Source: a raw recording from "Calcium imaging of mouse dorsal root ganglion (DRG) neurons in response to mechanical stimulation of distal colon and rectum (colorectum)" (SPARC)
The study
The authors image dorsal root ganglia (DRGs, T12 to S1) still connected to the mouse colorectum ex vivo, superfused with 32–34°C Krebs solution. They apply mechanical and chemical stimuli to the colorectum to characterise its sensory neurons and map where they lie.

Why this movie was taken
It is one of many recordings in a systematic survey of mice, ganglia and stimuli, not chosen for what it shows. It films the L1 DRG of a female mouse (29.9 weeks, saline group). VGLUT2 sensory neurons express GCaMP6f (brighter when calcium rises); only a small share of a ganglion's neurons serve the colon. The stimulus, read from the file name, is probably graded colorectal distension (15 to 60 mmHg steps); onset times are not recorded. "Lyr3" may mean a focal layer (unsure). Top: widefield fluorescence, reduced in size. Bottom: same field, aligned, each spot's rise over baseline relative to its surroundings (black none, white 4%), lightly smoothed. It hides field-wide changes; focus shifts, movement or debris can light it up, and rings or crescents are probably dust. One frame in 12 of 2100 kept (175), so brief events may be missed. No time stamps (complete recordings in this series last about 30–35 s) or scale.

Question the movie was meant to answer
Do any neurons in this ganglion change their calcium signal during the recording, and if so which and when?

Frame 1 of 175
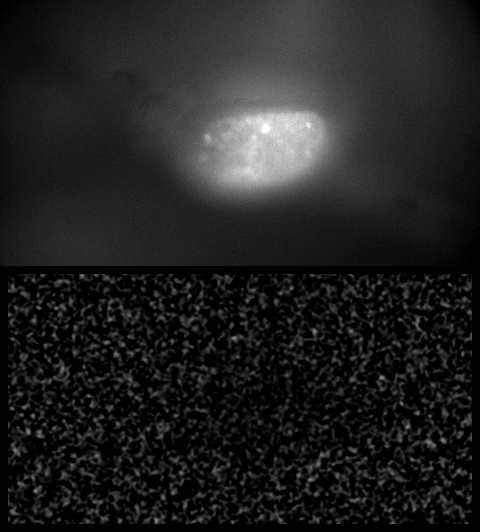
The L1 dorsal root ganglion houses the cell bodies of sensory neurons, each with one axon that splits toward the periphery and the spinal cord. A small share of them reach the colorectum, in mice mainly through the lumbar splanchnic nerves. Stretch of the gut wall opens mechanically gated channels in their endings. If that triggers spikes, these travel up the axon, and those that invade the soma open voltage-gated calcium channels there, so GCaMP6f brightens. The recording asks which somata receive such traffic, probably during stepped distension; graded steps could separate low- from high-threshold afferents.

At this moment the ganglion appears to be at rest. Its VGLUT2 neurons give the packed oval a mottled glow, with out-of-focus cells blurring its margin. A few somata stand out, notably one near the middle of the upper edge and smaller ones toward either end. Their brightness alone does not mean firing: they may express more GCaMP6f, sit closer to focus, or hold high resting calcium, as damaged neurons can. The rise-over-baseline map shows only fine noise, weaker over the ganglion because brighter tissue has proportionally less noise, and no soma-shaped rise. Whether the stimulus has begun is unknown.

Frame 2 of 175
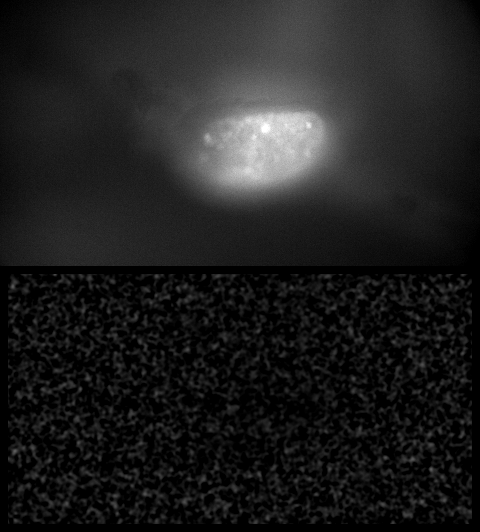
The ganglion's neurons remain quiet: no soma shows a calcium rise that stands out from the noise. The same few bright cells, near the upper edge and toward either end, keep their places and roughly their brightness, so they have a steady resting signal rather than a response under way. Some somata look slightly crisper, but the map shows no matching soma-shaped rise, so a small change in focus or noise is more likely than calcium entry. The map's speckle has faded across the whole field, tissue-free areas included, so this is not neurons calming down.

If this recording lasts the usual 30–35 s, only about 0.2 s has passed. GCaMP6f can begin to brighten in that time when a burst of spikes invades a soma, but weak or sparse firing could stay hidden. The silence fits an unstretched colon, or afferents still below threshold.

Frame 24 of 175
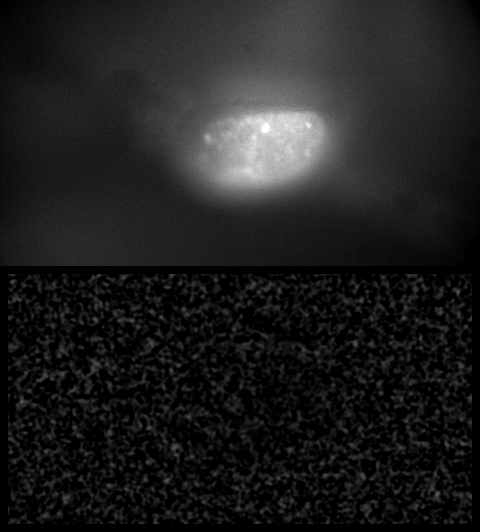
The ganglion's neurons stay silent through this stretch, about 4 s if the recording has the usual length. No soma-sized spot rises above the noise and persists in the map. The bright cell near the middle of the upper edge and those toward either end still hold their places without a sustained brightening, which strengthens the reading that their glow is a resting signal. The ganglion itself also lies still, as tissue would if nothing were yet pulling on its nerve.

The length of the silence now says more than the first instants could. A sustained train of spikes invading a soma should keep GCaMP6f bright across several of these frames, so strong, lasting firing in the in-focus cells is unlikely. Isolated spikes or deeper, blurred neurons could still be missed. Probably the colon is not yet distended, or pressure is below the threshold of any afferents housed here; without onset times, these cannot be separated.

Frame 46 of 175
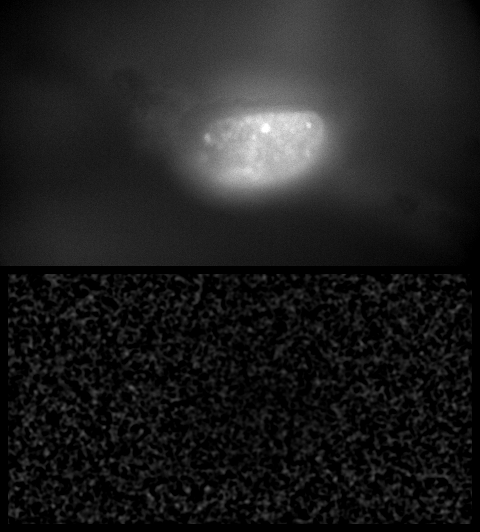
The ganglion's neurons stay silent through about 8-9 s, if the recording has the usual length. The bright soma near the middle of the upper edge and those toward either end keep a steady GCaMP6f signal, and no soma-sized rise persists in the map. One small particle drifts across between frames 25 and 33. It shades the cells beneath it by up to about a tenth as it passes over the ganglion near frames 29-31, then stands out as a bright spot just beyond the lower margin at frames 32-33 and is gone by frame 35. Because the spot travels and lies outside the somata, it is passing debris, not calcium entry.

A slowly adapting stretch afferent held above threshold would be expected to keep firing and stay bright across several frames, so none of the sharply seen somata appears to be doing that. Either distension has not begun, pressure is still too low, or few colonic afferents lie in this focal layer. A sideways shift of the ganglion begins in this stretch but is too small to show whether anything is pulling on its nerve. Sparse spikes or a brief burst at stimulus onset could still be missed.

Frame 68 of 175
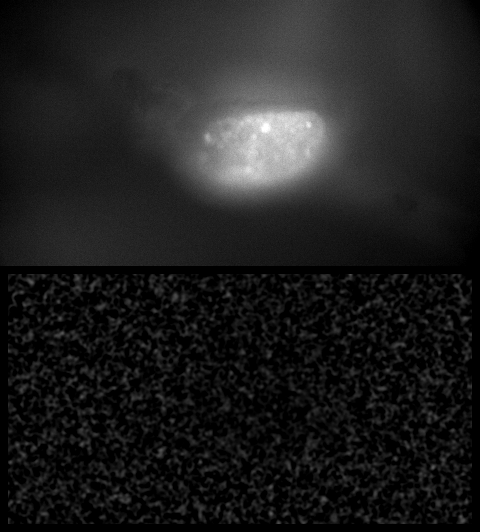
The ganglion's neurons remain quiet through roughly 12-13 s, if the recording has the usual length, but the tissue that holds them starts to move. From about frame 58 the ganglion shifts toward its upper edge by some 4-5% of a sharp soma's width and stays there. The bright somata near the upper edge and toward either end keep their GCaMP6f signal within about 1%, a change that follows the shift, and no soma-sized rise builds or persists in the map. An abrupt, held displacement fits a pull through the attached nerve or mesentery, as a filling colon could produce, though flow in the bath could also push the ganglion.

Silence here does not mean that the colon is unstretched. L1 neurons also supply skin, muscle and other viscera, so the few colonic cells may lie outside this focal layer or have thresholds not yet reached. Spikes in an axon can also fail to invade the soma, or admit too little calcium to exceed the noise. Steady firing present from the start would be part of the baseline and stay hidden in the map.

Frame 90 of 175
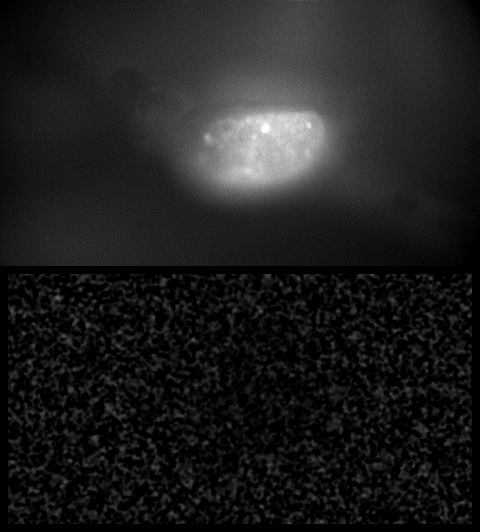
The ganglion's neurons stay quiet past the midpoint of the recording, roughly 15-18 s if its length is usual, while the ganglion slips back. The shift that began near frame 58 holds until about frame 82 and then reverses within two or three frames, so it lasted some 25 frames, or 4-5 s. Earlier work on this kind of preparation held each distension step for 5 s [PMC6513768], so a pressure step tugging the nerve is a plausible cause. The bright somata show no sustained GCaMP6f rise during it. At frames 88-90 the whole field dims by 1-2%, tissue-free areas included, which points to illumination or focus rather than to falling calcium.

The afferent pathway offers a reason why stretch might leave L1 silent. In mice, low-threshold muscular afferents make up about 10% of mechanosensitive splanchnic fibres against 21% of pelvic ones, whose cell bodies lie in L6-S1; serosal and mesenteric endings respond to stretch only at high intensity [PMC6288476]. Even an effective distension, particularly a mild one, might therefore recruit few L1 cells. The pressure at this moment is unknown.

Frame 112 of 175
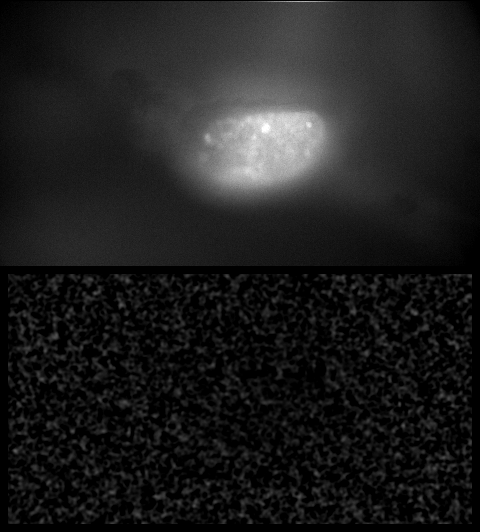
The ganglion's neurons stay quiet to roughly 19-22 s, if the recording has its usual length, although the tissue is being displaced again and further. From about frame 90 the ganglion moves toward its upper edge by roughly a sixth of a sharp soma's width and is held there through frame 112. This second, larger displacement fits a stronger pull from the colon, probably a higher distension step. The bright somata near the upper edge and toward either end hold a steady GCaMP6f signal, and no soma-sized rise lasts in the map. The faint arc at the ganglion's margin near frame 97 recurs in the same place in recordings of this ganglion at other focal layers, so it is probably dust on the optics revealed by the movement, not a firing cell.

The slow fall of somatic calcium narrows what could have been missed. After a strong burst, pumps and buffers usually take several tenths of a second or longer to clear the calcium, and GCaMP6f adds its own lag. Such a burst should leave a fading tail across a few kept frames, and none is evident in the sharply seen cells. Single spikes and deeper neurons remain open. Nor do somata join in as the displacement grows, as they might if pressure crossed successive thresholds.

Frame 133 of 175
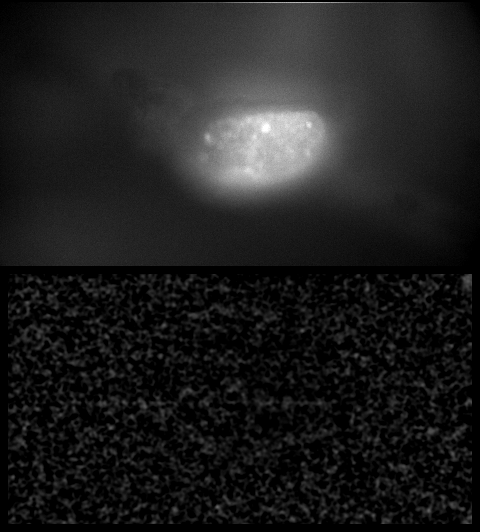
The ganglion's neurons stay silent to roughly 23-27 s, if the recording has its usual length, through the strongest pull so far. The second large displacement lets go near frame 115, the ganglion settles back for about eight frames, and near frame 123 it jumps toward its upper edge by about a third of a sharp soma's width, roughly twice as far, and stays there. Growing displacements with short rests between them fit rising distension steps. The bright somata keep a steady GCaMP6f signal, and no soma-shaped rise persists. The straight line across the field, the bright far corner and the thin crescents over the ganglion all appear with the jump. They fit camera, frame-edge and dust patterns against which the tissue has moved, not calcium entry.

The silence also bears on background firing. In other work, uninjured sensory neurons seldom fire without input from their endings, whereas injury or inflammation can make some active spontaneously. No such activity is evident in the sharply seen cells, which would fit this saline-group animal if saline is an uninflamed control. Without a known response to compare, however, silence alone cannot show that the colonic afferents and their nerve are intact and excitable.

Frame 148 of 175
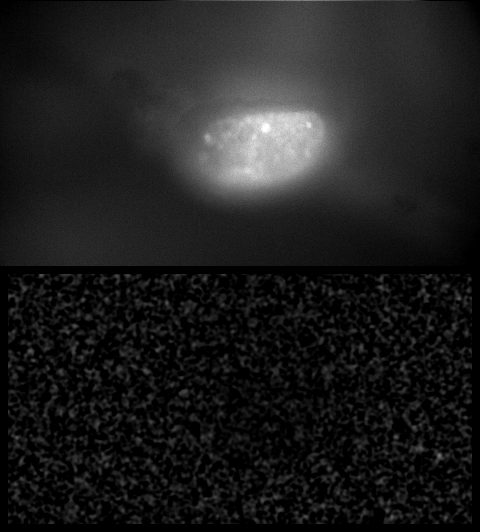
The ganglion's neurons stay quiet to roughly 25-30 s, if the recording has its usual length, as the largest displacement ends. The ganglion is held until about frame 146 and is nearly back at rest by frames 148-149, so this pull also lasted about 25 frames, or 4-5 s. The bright somata keep a steady GCaMP6f signal, and no soma-shaped rise builds among the packed cells. The straight line and bright corner vanish with the return, which supports reading them as products of the shift.

Thin crescents recur in most of these frames, one just beyond the end of the ganglion and others over its cells. They stay fixed, appear at the same places in recordings of this ganglion at other focal layers, and go when the tissue returns, so they are probably dust on the optics rather than firing neurons. A small spot at frame 148 lies well away from the ganglion, where no somata are evident.

Thus a stimulus probably strong enough to drag the ganglion recruited no detectable afferent in this focal layer. That the pull marks the highest distension step is likely but not recorded.

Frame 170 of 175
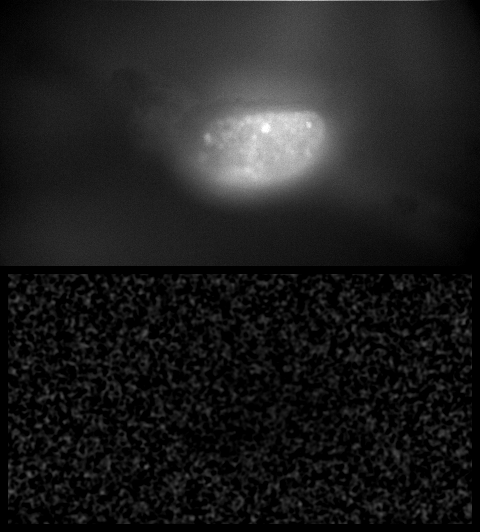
The ganglion's neurons show no detectable calcium response to roughly 29-34 s, if the recording has its usual length, and the tissue stays close to its starting position. After the largest displacement a small offset, about 5% of a sharp soma's width, eases only partly, as stretched tissue might creep back. No further pull follows. The bright somata near the upper edge and toward either end keep a steady GCaMP6f signal, and no soma-sized rise persists in the map. The crescents over and beside the ganglion and the spot away from it, noted by frame 148, are gone, which supports reading them as movement or noise.

So the answer for this layer is that no sharply seen neuron shows a sustained or stepwise response, even though the ganglion was probably tugged by a distending colon. That is compatible with few colonic stretch afferents among these cells, thresholds above the pressures reached, or spikes too sparse or brief to detect. Firing that was already steady at the start also remains hidden. A test such as raising potassium, or stimulating the nerve, could show whether these somata can still respond.

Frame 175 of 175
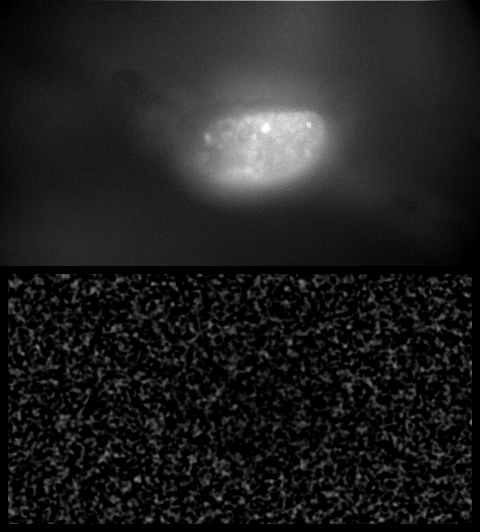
The ganglion's neurons stay quiet to the last frame, about 30-35 s if the recording has its usual length. The bright somata near the upper edge and toward either end keep a steady GCaMP6f signal, and no soma-shaped rise appears among them. The map's speckle strengthens in the final frame, but it does so in cell-free areas too and least over the ganglion. It mirrors the stronger speckle of the first frame, so it probably reflects less smoothing at the recording's ends rather than neurons starting to fire.

The recording therefore gives no evidence of a neuron in this layer responding, either during a stimulus or in a late burst as one ended. It does not show that L1 lacks colonic afferents: they may lie at other depths, have higher thresholds or prefer probing to stretch, and sparse spikes could be missed. Other focal layers of this ganglion, or L6-S1 ganglia in the same mouse given the same stimulus, would help to separate these possibilities.

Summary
Sensory neurons in the L1 ganglion receive spikes from endings in the body, a few of them in the colorectum. When stretch opens mechanically gated channels in these endings, spikes travel up the axon. Those that invade the soma open voltage-gated calcium channels, and GCaMP6f brightens. Calcium clearance usually takes several tenths of a second or longer, so a strong burst should span several kept frames.

In this movie, the in-focus VGLUT2 neurons stayed quiet from frame 1 to frame 175, about 30-35 s if the length is usual. A few bright somata, near the upper edge and toward either end, kept a steady resting signal. The ganglion itself was moved: slightly at frames 58-83, by about a sixth of a sharp soma's width at 91-115, and by about a third at 123-148, each for some 25 frames (4-5 s). This probably reports rising distension steps pulling on the nerve. No cells joined in with them. A particle drifted across the ganglion at frames 25-33.

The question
No, I saw no neuron in this layer change its calcium signal convincingly. Frames 1, 46, 90, 148 and 175 show the same bright somata at similar brightness, with only speckle over the ganglion in the map. The arcs near frame 97 and at 123-148 reappear at the same places in recordings of this ganglion at other focal layers, so they are probably dust. The small spot at frame 148 lies away from the ganglion and had gone by frame 170.

The movie answers partly. A soma rise of about 4% held for 5 s should have stood out, and a T12 ganglion in another mouse shows rises of several percent during distension. A brief 2% rise would usually be missed here. Single spikes, events between kept frames, deeper neurons, a field-wide rise and steady firing from the start also remain possible. With no recorded pressure or positive control in this ganglion, the silence cannot be assigned to high threshold, few colonic cells or lost excitability. An absent stimulus is now less likely.

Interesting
1. A few somata rest much brighter than their neighbours, without fluctuating. They could express more GCaMP6f, sit closer to focus, or hold high calcium after damage. The core of the brightest is saturated in the picture, so its steadiness rests on its rim and the map. A focal stack, a calcium-independent reference label, a viability dye and high potassium at the end would separate these causes.

2. No sharply seen neuron showed obvious spontaneous activity. This fits healthy, uninjured afferents, but also inexcitable cells or a blocked nerve. I am fairly sure of the silence at this sensitivity and unsure of its meaning. Stimulating the nerve and applying potassium, then comparing inflamed animals, would test it.

3. The tissue may itself record the stimulus. The displacements grow step by step, start about 33 frames apart and each last 25. Both other focal layers of this ganglion show the same sequence, one of them about 13 frames later. An L2 ganglion from another mouse under the same probable stimulus shows weaker shifts with similar timing; a recording with mucosal shear does not. Published distension steps in this kind of preparation last 5 s [PMC6513768]. A first step near frames 25-50 is probable from the spacing but barely visible here. I am fairly confident that these mark distension and unsure of the pressures. Recording pressure and colon video alongside ganglion displacement would settle it.

